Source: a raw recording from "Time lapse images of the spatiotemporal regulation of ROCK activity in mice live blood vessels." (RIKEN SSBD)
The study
Subcutaneous arterioles of living mice were imaged by two-photon microscopy before and after focal laser ablation. Mice expressed FRET biosensors for ROCK, ERK or PKA, or a calcium sensor in smooth muscle; some received fasudil, hexamethonium, atropine or PBS.

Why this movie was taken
It is one of several ablation trials filed under "Fig4C Duration", with control, hexamethonium and atropine groups, apparently to compare responses between treatments. This mouse was given hexamethonium (ganglionic nicotinic receptor blocker), presumably beforehand; dose unknown. Single panel, one optical plane, 186 x 74 µm (0.290 µm/pixel). Grey is the sum of two near-identical emission channels, probably a widely expressed FRET biosensor (label not recorded); it shows structure, not enzyme activity, and is not specific to smooth muscle. 108 frames, 1.26 s apart, 0 to 135 s. Frames 1-25 are baseline; frames 26-33 are black (no images); imaging resumes at frame 34 (42 s). Ablation is inferred to fall in this pause and was not imaged. Saved target spot, presumably the ablation site: 48% across, 61% down. Frames are means of 2 raw frames, smoothed, with fixed contrast and no motion or focus correction, so focus or stage shifts may remain. Oblique streaks in the lumen are probably moving blood cells.

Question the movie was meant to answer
Does the arteriole's appearance or width change after focal laser ablation under hexamethonium, and if so where and for how long?

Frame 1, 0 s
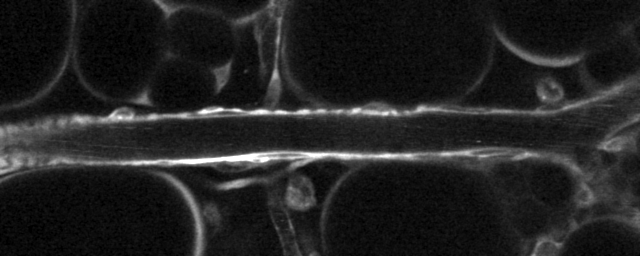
This is a small arteriole running through subcutaneous fat, kept open by the balance between blood pressure and smooth muscle tone. The muscle cells wrap around the vessel: they are probably the beads along one wall, where the optical plane cuts them end-on, and the transverse bands at one end, where it grazes the wall. Endothelium lines the lumen, and the slender cells with dark, probably nuclear, gaps along the opposite wall may be endothelial or adventitial. Adipocytes press close on both sides, their lipid excluding the sensor so that only thin rims of cytoplasm show.

In arterioles generally, calcium entry activates myosin light-chain kinase, while ROCK restrains myosin phosphatase and so prolongs contraction. The laser will apparently target the wall near mid-segment, beside a rounded perivascular cell. Hexamethonium should block transmission through autonomic ganglia, so a reflex relayed there should be weakened, while muscle, endothelium and postganglionic nerve endings can still respond directly to injury.

For now the vessel is relaxed enough to be patent: its lumen is roughly 11–12 µm wide at mid-segment, without a focal constriction, and faint streaks suggest blood cells are flowing. One frame cannot show how much resting tone it holds, and brightness does not report ROCK activity.

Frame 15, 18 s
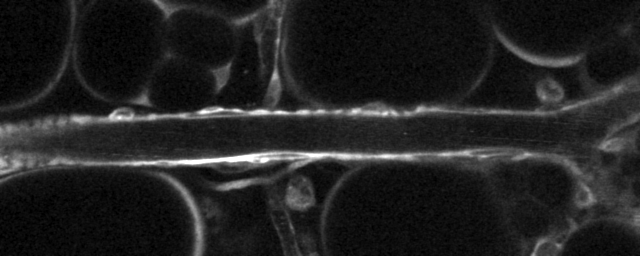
The arteriole is holding a steady diameter, so smooth muscle tension and blood pressure stay balanced through these 18 s of baseline. Both walls keep their positions at mid-segment, the lumen remains about 11–12 µm wide, and the probable muscle profiles along one wall keep their shape and spacing, with no sign of a cell shortening. Many arterioles show vasomotion, rhythmic changes in diameter over seconds to tens of seconds driven by muscle calcium oscillations; none is evident here, although a slower cycle could be missed.

Blood keeps flowing: fine streaks appear at different places in the lumen from one moment to the next, as expected of cells crossing during the scan. Their varying number does not measure flow speed.

If hexamethonium was already acting, this steady calibre is the vessel's state with ganglionic drive reduced, but without a pre-drug view its effect on resting tone is unknown. This stability makes a later sustained narrowing easier to recognise.

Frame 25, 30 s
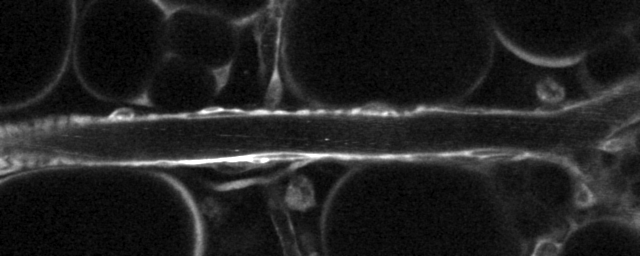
The arteriole reaches the end of its baseline without visibly changing tone. Its lumen is still about 11-12 µm wide at mid-segment, and the probable muscle profiles keep the same outlines and spacing. Thirty seconds of steady calibre weakens the case for fast vasomotion, with a period up to about half a minute, at any amplitude visible here. It does not exclude a slower cycle, nor calcium or ROCK fluctuations too small to move the wall.

Blood is still passing through the lumen, as short streaks and one bright speck appear briefly at changing positions; the speck is probably a passing cell or particle.

Near the presumed target, the wall is continuous, the slender cells lie flat along it, and the rounded perivascular cell keeps its shape, so there is no sign of injury yet. This is the last image before the pause, making it the reference for any later narrowing or wall damage.

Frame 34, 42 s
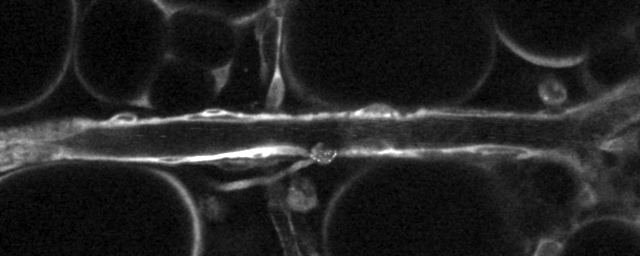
The arteriole has been wounded and has narrowed along its whole imaged length during the 12 s pause. The previously continuous wall is interrupted at the target by a speckled clump about 7-8 µm across that bulges slightly into the lumen. It is probably debris from ruptured wall cells, though adhering platelets could contribute.

Beside the wound the lumen has fallen from about 11 to 7-8 µm. The outer wall has also drawn in by about 2-3 µm toward both ends of the field, some 70 µm and more from the wound, and by about 1.5 µm in the middle of the tapering side. Wall thickening and merging of the muscle profiles opposite the wound fit muscle shortening. A focus shift may contribute, notably at the banded end, but neighbouring adipocytes moved only about 0.4 µm, favouring real constriction.

Injury probably raised muscle calcium through membrane damage and released ATP. Such early narrowing far from the wound suggests a spreading signal; smooth muscle gap junctions can carry calcium waves and constriction along an artery [PMC6169741]. ROCK could sustain it. If hexamethonium was effective, this early constriction does not require a ganglionic relay. Streaks persist in the lumen, so blood probably still flows past the wound.

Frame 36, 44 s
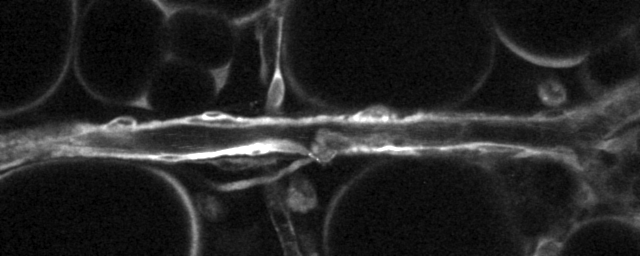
The arteriole is probably plugging its wound with platelets while its muscle keeps shortening. In 2.5 s the clump pushes from the wall most of the way across the lumen, first as a lobed mass and then with a band trailing along one side. This growth is too fast for cells crawling in and favours aggregation from blood, so my earlier reading of mainly ruptured-cell debris now looks wrong. The bright specks that stay at the outer rim may be the debris. Escaping or swelling wall cytoplasm remains possible, and part of the band could be wall grazed by the optical plane.

Platelets generally bind exposed collagen and von Willebrand factor, then recruit others through ADP and thromboxane. Thromboxane could also reinforce constriction through calcium and RhoA-ROCK.

Just beside the wound, on the side away from the trailing band, the lumen narrows from about 7 to 4-5 µm as both walls move inward. Muscle farther away shortens just as fast: the vessel's outer width drops by a further 1-2 µm on both sides, and the lumen at the far tapering end nearly closes. Only a 1-2 µm gap remains beside the clump in this plane. Streaks still appear next to it, so flow has probably not stopped.

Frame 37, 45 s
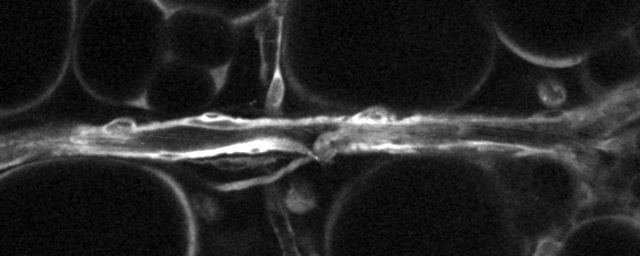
The arteriole is contracting quickly along its whole length. Within about 1.3 s its outer width falls by roughly another 1 µm on both sides of the wound, and on the side away from the band a dark cleft opens between the muscle layer and the slender outer process, which barely moves. The muscle is therefore pulling away from its surroundings rather than the whole field shifting.

On the band side, sensor-bearing material now spans the lumen from wall to wall for roughly 25 µm. The walls there are converging, so contraction is probably crowding endothelium and inner wall into the shrinking lumen; the lengthwise texture would suit endothelium. The optical plane may also be grazing the roof or floor of the vessel, because a nearby adipocyte rim and the rounded perivascular cell shift and blur. Platelets swept along by flow could contribute, but my platelet explanation for the band now looks weaker, though a plug at the wound remains plausible.

Complete closure or stopped flow cannot be concluded, because a dark gap remains beside the clump.

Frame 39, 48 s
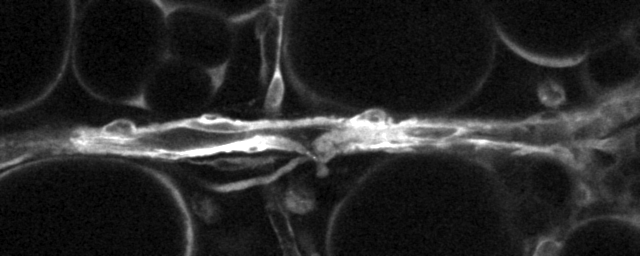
The arteriole is still contracting on both sides of the wound. Since 45 s its outer width has dropped by about another 1-2 µm to roughly 10 µm on the band side, and the tapering lumen has thinned to a short spindle. The sensor-bearing band brightens and loses its dark lengthwise gaps, while next to it a smooth oval about 15 µm long and 3-4 µm wide emerges, aligned with the vessel. Its size, outline and orientation suit the sensor-poor nucleus of an endothelial cell, which supports endothelium bunched and brought into the plane by the closing wall over a platelet-filled lumen; a pocket of residual lumen is less likely but possible. A focus shift contributes, and the brightening does not report ROCK activity.

At the wound, the clump has abruptly put out a bud about 3 µm wide toward the tissue, and it persists. Pressure may be forcing platelets or cytoplasm through the breach, or an injured cell may be blebbing; in mouse vein punctures, platelets gather on the tissue side and cap the hole [PMC8445961]. No spreading leak of sensor-bearing material is visible. Streaks of blood cross the remaining tapering lumen at 47 s, though flow past the clump remains uncertain.

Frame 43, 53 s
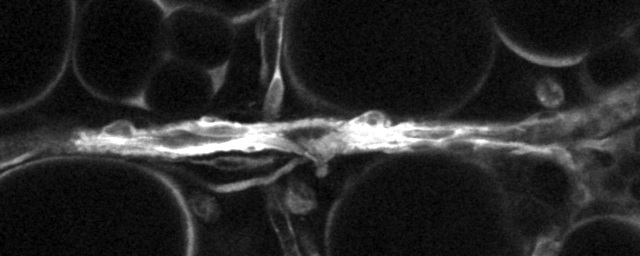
The arteriole is near its strongest constriction. Its outer width has fallen from about 16 µm at baseline to about 9-10 µm on the tapering side and toward the flared end, a drop of more than a third, and most of the lumen in this plane has closed. The change has slowed to about 1 µm since 48 s, as expected when shortened muscle approaches its limit. On the side of the wound away from the band, the remaining spindle of lumen shrinks further and sensor-bearing material bridges the walls just short of the wound.

Both outer borders have converged smoothly since imaging resumed, which favours contraction that crowds the inner wall into the lumen. Nearby adipocytes and perivascular cells have shifted by 1-2 µm or changed in sharpness, so grazed wall probably makes the closure look more complete than it is.

At the wound, the clump keeps its bud, with no spreading leak, consistent with a stable plug. A dark pocket now shows clearly between clump and opposite wall, so the plug does not fill the vessel in this plane; whether blood passes is uncertain.

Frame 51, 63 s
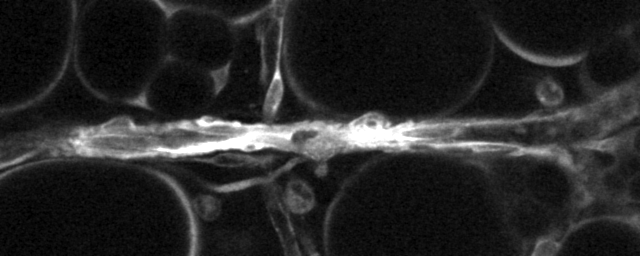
The arteriole begins to relax away from the wound while the muscle beside it stays clenched. Since 53 s the outer wall has widened by about 2 µm at the tapering end and toward the flared end, but on either side of the wound it holds at its narrowest or still draws in slightly. A nearby adipocyte rim is also sliding back by about 1 µm, so a change of optical plane may add to this, but similar easing at both ends makes fading contraction the better explanation. The injury signal would be expected to last longest at its source.

On the tapering side, below the bulging cell, a lengthwise smooth oval nearly 20 µm long appears by 57 s. It is probably a slice of lumen reopening between the separating walls, though another endothelial nucleus is possible. Toward the flared end, a dark channel roughly 4 µm wide becomes clearer by 63 s.

The dark pocket beside the clump shrinks from about 16 to 7-8 µm long, mostly by 57 s, then changes little, as expected if platelets keep joining the plug or the opposite wall presses inward. The bud persists without a spreading leak, so the plug seems to hold.

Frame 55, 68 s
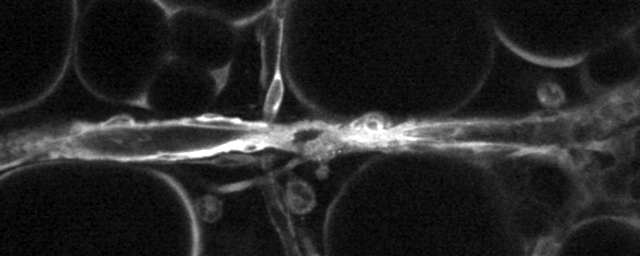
The arteriole keeps relaxing on the tapering side of the wound, where an open lumen now shows. Its interior darkens slightly by 67 s, then by 68 s a spindle of lumen about 7 µm wide and 50-60 µm long stands out between thin, sharp walls, with compact bodies inside that are probably slow-moving blood cells. The smooth oval below the bulging cell merges into this space, so it was a slice of lumen rather than an endothelial nucleus.

The suddenness is probably optical: the outer width jumps by 1-2 µm at 67-68 s as a process alongside the vessel fades, so the plane has shifted toward the vessel's middle. The jump nevertheless falls within a steadier widening, from about 9 µm at 53 s to 11 µm by 66 s, which supports real muscle relaxation.

Near the wound the lumen tapers shut in this plane, and sensor-bearing material still bridges the walls. The outer wall there remains close to its narrowest. The clump and bud persist, but the pocket beside them is slightly larger, so further sealing is not supported. Constriction therefore remains strongest close to the injury, and flow past it is unproven.

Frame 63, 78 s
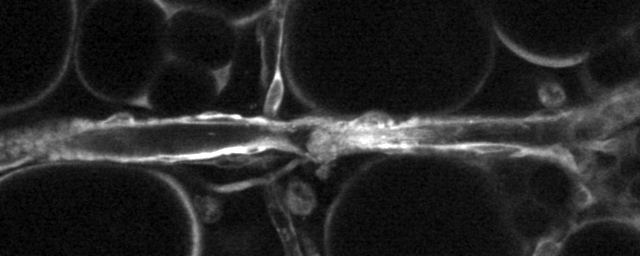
The arteriole is relaxing toward the wound from the tapering side, while the plug probably spans the remaining gap. Away from the wound the outer width grows from about 12.5 to 13.5 µm since 68 s and the lumen reaches about 8 µm. Closer in, where the walls had met, they part smoothly and leave a neck about 3 µm wide that opens onto the plug's face. Relaxation thus reaches the muscle beside the injury last, as expected if the constricting signal is strongest there.

The dark pocket beside the clump shrinks by 69 s, holds a bright speck, probably a captured platelet or debris, at 72-73 s, and is largely replaced by a rounded mass reaching the opposite wall by 74 s. Platelets joining from blood would fit this. The optical plane is still shifting slightly, so some of the plug's apparent growth could also be a new slice.

Blood cells still appear as compact specks in the tapering lumen, suggesting slow movement, but blood passing the plug is not shown.

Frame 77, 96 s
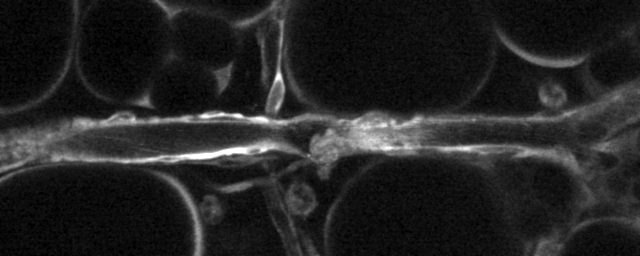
The plug is probably losing or rearranging material on the side facing the opposite wall, and blood may be getting past the wound again. At 78-81 s the mass still meets that wall. By 85 s its face has drawn back, and small fragments sit in the widening dark neck at 87-90 s. This suits loosely attached platelets being shed, as unstable plugs often do under flow, while the core and outer bud stay anchored. The wall opposite is still easing outward, which could also help to open the gap. The plug spans the gap only briefly, if at all.

Blood cells in the tapering lumen appear as compact specks at 81-91 s, suggesting slow movement. Oblique streaks then appear on both sides of the wound from 93 s. Faster flow on both sides at once would fit blood crossing the injured segment, though passage through the neck itself is not seen.

The tapering muscle has relaxed further: its lumen widens to about 9 µm by 88 s and then levels off, still short of the baseline 11-12 µm. The flared-side channel clears, but a ring within the cell bulging from the opposite wall comes and goes and the band dims by 93 s, so focus contributes there.

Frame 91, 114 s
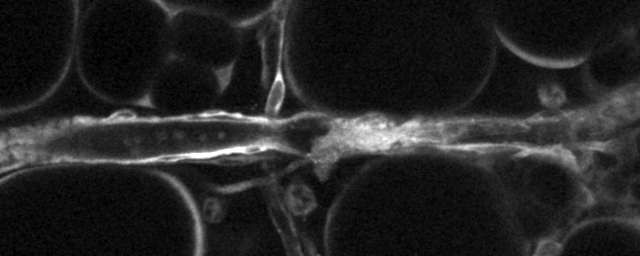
Blood flow on the tapering side is slowing almost to a standstill, so the brief faster flow has probably ended in renewed blockage. Through 98-105 s passing cells draw oblique streaks there, and streaks also cross the flared side at 98 and 103 s. By 107 s short dashes mix with compact spots, and by 114 s several rounded bodies about 2-3 µm across lie in a loose row. Cells would look this round only if they barely moved during the scan. Their size, and signal above the plasma, suit sensor-bearing platelets, though red cells are possible.

The obstruction probably lies at or beyond the wound. From 102 s the clump merges with the neighbouring band, and by 107-114 s this material spans the vessel, leaving a dark pocket ending blindly at its face. Platelets packing in or renewed contraction could do this, but the flared channel also greys during a brief focus change at 111-114 s, so grazed wall contributes.

The tapering muscle is not the cause: its lumen has eased to about 9-10 µm, most of its baseline width, so flow is failing even as that side of the vessel opens.

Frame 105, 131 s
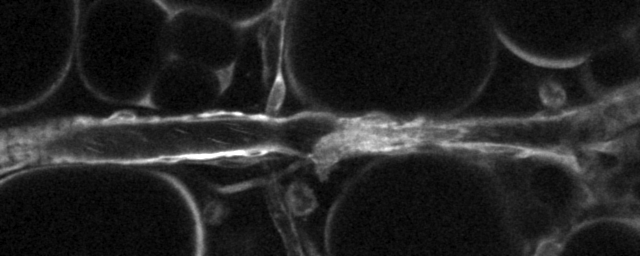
Blood moves again, but intermittently, so the wounded arteriole is probably only partly or unstably obstructed. At 116-126 s blood cells are compact spots or short dashes on the tapering side, and compact spots also appear on the flared side. At 129-130 s long, shallow streaks cross both sides, and by 131 s those on the tapering side shorten again. Flow changing together on both sides suggests that blood crosses the injured segment, perhaps past the plug outside this plane, although the crossing itself is not seen. My 114 s inference of renewed blockage now looks too strong.

On the flared side, about 40 µm from the wound, the vessel narrows again: its outer width falls from about 12 to 9 µm by 124 s and partly recovers by 129 s. The tapering side does not change with it, so this may be renewed local contraction that helps to throttle flow, but a tilt of the optical plane remains possible.

The clump and outer bud stay anchored. The tapering lumen is about 9-10 µm wide against 11-12 µm at baseline, so about 90 s after imaging resumed its muscle has largely but not fully relaxed; beside the wound it still holds only about 6 µm.

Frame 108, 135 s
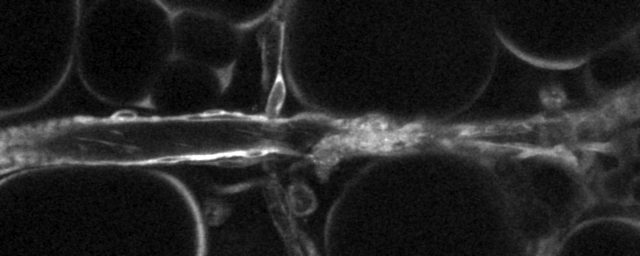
The arteriole ends the recording mostly relaxed on the tapering side but still constricted beside its wound, with blood moving in fits and starts. On the tapering side, short streaks give way to compact bodies and brief dashes at 132-134 s, then longer shallow streaks return by 135 s, some close to the neck. Flow is therefore probably changing within seconds. A shifting platelet plug or varying pressure could cause this, but passage through the wound is still not seen.

On the flared side, sensor-bearing material fills much of the channel, leaving a slit about 2 µm wide beside one wall. The outer borders draw in by another 1-2 µm there, but surrounding cells shift at the same time, so grazed wall cannot be separated from renewed contraction.

The tapering lumen is about 10 µm wide, close to its baseline of 11-12 µm, although the same shift may inflate this last step; near the neck it remains about 6 µm, and the plug and bud stay anchored. Narrowing beside the wound thus lasts at least 93 s after imaging resumed. If hexamethonium was effective, a ganglionic relay is required neither for the constriction nor for its partial reversal; whether the drug weakened or shortened either needs matched control movies.

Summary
Arteriolar smooth muscle sets lumen width against blood pressure; when a vessel is cut, contraction and platelets together limit blood loss. Over 0-30 s the vessel held a steady 11-12 µm lumen with blood flowing. By 42 s, after the unimaged ablation, the wall was broken and the vessel had narrowed along its whole imaged length. Constriction deepened until about 53 s, when the outer width had fallen from about 16 to 9-10 µm and little lumen remained in this plane; grazed wall probably exaggerated the closure. A clump, probably mainly platelets, pushed into the lumen by 44 s and put out a bud toward the tissue at 47 s, with no visible spreading leak. Relaxation began away from the wound after about 55 s and reached its neighbourhood last. The tapering lumen was about 7 µm wide at 68 s, 9 µm at 88 s and 10 µm at 135 s. The clump spanned the gap at 74-81 s, drew back by 85-96 s, then merged with neighbouring material from 102 s. Flow quickened on both sides at 93-105 s, nearly stopped at 114 s and returned intermittently at 129-135 s.

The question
Largely answered for this vessel. Under hexamethonium the wall breaks, a plug forms and the arteriole constricts strongly on both sides within about 11 s of imaging resuming. On the tapering side it then recovers most of its width by 88-135 s. Beside the wound the lumen is still only about 6 µm at 135 s, at least 93 s after imaging resumed, so the full duration there is not captured. The flared side eases to about 12-13 µm outer width by 96 s, then narrows again near 124 s and at the end, where focus confounds it. Another hexamethonium trial also reopened away from a persistently tight wound segment, supporting real relaxation over focus drift. Onset is hidden in the pause, and without a matched comparison hexamethonium's effect is unknown.

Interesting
1. Relaxation starts away from the wound and reaches it last, leaving a tight neck. A spreading calcium signal could fade while local ROCK activity or platelet thromboxane holds contraction. The pattern is fairly secure, its cause unknown. Rapid volume imaging with smooth-muscle calcium and ROCK sensors, with or without fasudil or a thromboxane-receptor blocker, would separate these.

2. Blood switches between compact bodies (114 s, 122 s) and long streaks (93-105 s, 129 s), with similar changes on both sides of the wound. Flow may cross the segment in bursts as the plug shifts or the flared side narrows again. Changing speed is fairly likely, its cause uncertain. Fast line scans with plasma dye on both sides, plus blood pressure recording, would test this.

3. The clump grows within seconds, loses material at 85-90 s and keeps an anchored outer bud. This could be a stable platelet core with a loosely attached outer layer. Moderate confidence; injured-wall cytoplasm could contribute. Label platelets with anti-GPIbβ and fibrin with an antibody, and repeat with P2Y12 blockade, which limited outer capping in mouse vein punctures [PMC8445961].

